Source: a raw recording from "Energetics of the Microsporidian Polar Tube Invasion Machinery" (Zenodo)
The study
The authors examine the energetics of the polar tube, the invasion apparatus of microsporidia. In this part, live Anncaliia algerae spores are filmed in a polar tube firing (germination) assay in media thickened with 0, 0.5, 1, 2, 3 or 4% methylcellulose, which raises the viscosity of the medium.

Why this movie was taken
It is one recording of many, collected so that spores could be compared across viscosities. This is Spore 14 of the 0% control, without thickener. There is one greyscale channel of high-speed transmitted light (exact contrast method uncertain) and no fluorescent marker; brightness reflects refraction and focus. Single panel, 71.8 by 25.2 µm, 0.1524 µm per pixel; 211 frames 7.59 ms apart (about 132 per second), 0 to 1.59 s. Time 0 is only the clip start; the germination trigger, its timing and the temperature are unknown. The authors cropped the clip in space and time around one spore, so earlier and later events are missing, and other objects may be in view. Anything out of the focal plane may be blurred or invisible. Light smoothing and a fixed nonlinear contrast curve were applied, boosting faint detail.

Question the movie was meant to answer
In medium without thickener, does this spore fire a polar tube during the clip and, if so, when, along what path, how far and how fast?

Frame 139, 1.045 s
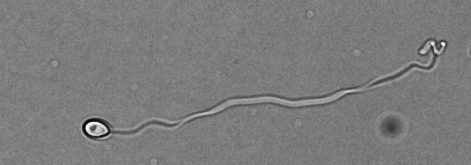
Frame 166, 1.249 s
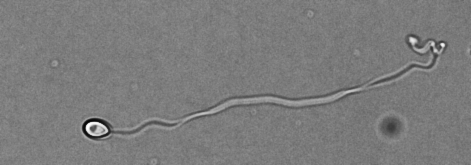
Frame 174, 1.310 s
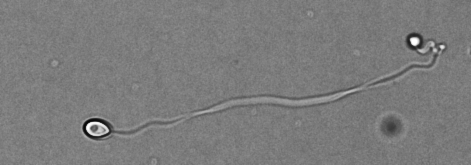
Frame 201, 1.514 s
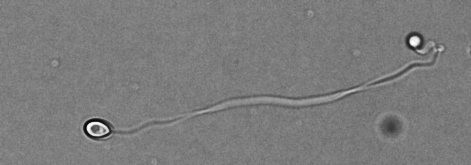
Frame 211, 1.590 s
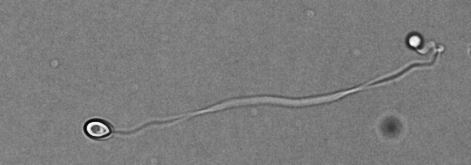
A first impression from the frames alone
Cargo leaves as a burst: over half of the droplet's apparent final volume appears within about 23 ms. Seen: at 1.249 s the tube ends in an angular head about 1 µm across. By 1.272 s it is a round droplet with an outer rim of about 2.4 µm, and it then creeps to about 2.9 µm. If the rim scales with true size, (2.4/2.9)^3 is about 57% of the final volume, delivered in three frame intervals after a wait of about 0.8 s from the end of fast extension. Inference: with an assumed tube bore of 0.1-0.2 µm, and even half the rim diameter as the true size, the needed mean flow exceeds the tip's peak speed of about 370 µm/s. Cargo release may therefore be a separate, faster hydraulic event than eversion, with an opening or unblocking step at the tip. Rapid water uptake or membrane unfolding could instead inflate a smaller cargo.

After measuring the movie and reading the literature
Droplet bursts out as the tube fades
In four of six filmed spores a cargo droplet appeared abruptly at the end of the infection tube, and in two of those four the tube clearly faded from the spore end outward at the same time, as if a column already loaded in the tube were being pushed out.

What is untested comes first: nothing is labelled, so whether material, water or tube shape is changing is inferred, and the trigger was not tested.

The droplet does appear suddenly. Frame 165 ends in a plain taper, 166 in an angular blob, 168 in a round droplet, while background change stays flat. An abrupt droplet was seen in 4 of 6 movies including this one; one other was too blurred and one released nothing. The claim of over half the volume in 23 ms is insecure: about 53% by rim, about 30% by bright core, and the cubed rim exceeds a whole dormant spore. Growth has two steps, 166-168 and 171-177, so release takes roughly 0.1 s. The preceding 0.8 s was not a true wait, as the tip still crept and curled.

The reader argued from an assumed bore. The tube offers another clue: during release it fades, from spore end outward. This was robust in 2 of 4 bursting movies, at 547 µm/s here over 6-35 µm of a 57 µm path, and about 770 µm/s in 1% Spore 5. It was weak in Spore 10 and not found in Spore 8, which moved sideways. Spore 2, without release, did not fade comparably. Here the edge outran the tip's own peak of about 346 µm/s; that comparison rests on one movie.

The best reading (inference, about 60%) is a preloaded column discharged as a unit, with its rear edge leaving a fainter tube. Wide filled and narrow empty tubes in another species fit (PMC10931468). Against it, the distal tube in this movie dips before the edge arrives and later regains most contrast, as a focus change or relaxation wave might give. Ranges were also picked after viewing the kymograph.

The burst is known. PMC7526891 reports a static phase of 790 +/- 360 ms before cargo emerges; the source paper says nuclei pause, then are abruptly expelled by a second driver. New, as far as the passages read show, are the two-step growth and the fading edge. Frixione 1992 was not reachable.

The source model predicts expulsion coincident with or slightly after wall buckling. Visible spore changes fell both before and after release: here about 0.34 s before and 30-50 ms after; in Spore 10 over 1 s before, and weakly after; in Spore 5 about 0.13 s after. Tilt or focus could produce these, so they neither support nor refute the model. Labelled cargo filmed with spore shape would decide.

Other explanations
1. Water uptake or membrane unfolding inflates a small cargo (about 10% as main cause; plausible for the late creep). For: growth continues after 180; the Nosema bombycis sporoplasm membrane is said to expand like a bubble (PMC10865828). Against: predicts no ordered fading along the tube.
2. A narrowing or pressure-relaxation wave rather than a trailing cargo edge (about 15%). For: tubes straighten and shift at release; main's distal end dips first and recovers. Against: the later main step, and Spore 5, run spore-to-tip, whereas relaxation from an opening tip should run the other way.
3. Focus change or lateral motion (about 15%). For: the distal recovery in main; Spore 8 unusable. Against: flat background; same speed in main and Spore 5 with a +/-2.5 µm window. That window does not correct for tilt out of focus.
4. Spore-wall buckling as trigger (not decided; it is a driver of rival or main readings alike). Visible spore changes: main, a rise at 120-125 (about 0.34 s BEFORE onset, ratio up to 1.30) and one at 170-173 (30-50 ms AFTER, up to 1.36); Spore 5, 264-267 (about 0.13 s after; its first ~105 frames shift, so earlier changes cannot be tested); Spore 10, a large change at about 131-146 (over 1 s before) and a weak one at 297-303 (after). Checks. None of 3 coincides with onset, but tilt or focus could cause them and a dent facing the lens could be missed.

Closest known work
Nearest: PMC7526891 (opened, passages). A. algerae static phase 790 +/- 360 ms, then round cargo at the tip; nuclei pause, then move; nuclear speed approaching 270 +/- 115 µm/s; tube waves flatten as cargo emerges. Same wait and sequence. Left as new: two-step droplet growth over about 0.1 s and the outward fading front with its speed.
PMC10942582 (opened, passages): same dataset; abrupt second-stage expulsion with its own driver. Differs: nuclei, not droplet growth or tube fading.
PMC10931468 (opened, passages): Vairimorpha necatrix, wide filled and narrow empty tubes; triphasic firing. Differs: static snapshots.
PMC10865828 (opened, passages): droplet and bubble-like membrane expansion, stained N. bombycis, minutes.
PMC10381864 (opened, passages): review, same three phases.
PMC7021473 (not opened, abstract): N. bombycis sporoplasm 3.64 µm wide.
Frixione et al. 1992, on sporoplasm expulsion dynamics, is cited by these papers but was not reachable and may already contain part of this.

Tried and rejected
Half-drop timing of the front gave no usable speed (main came out negative); replaced by time of steepest drop, over ranges chosen after viewing the kymograph, which favours finding a front. Beyond 35 µm in main no front could be followed. Spore 8 failed twice (path through other spores, then lateral motion) and counts as not found. Spore 10 weakened with the wide window. First spore box in main cut off the spore's top; repeated in full, which confirmed the change at 170-173 and showed an earlier one at 120-125, so 'no spore change before release' was dropped. Absolute volumes from the rim were rejected. Projection: these are single-plane transmitted images, so tube contrast mixes width, content and focus; cropping hides earlier events; smoothing and the asinh curve are fixed over time and cannot create a moving step or a sudden onset, but do distort sizes.

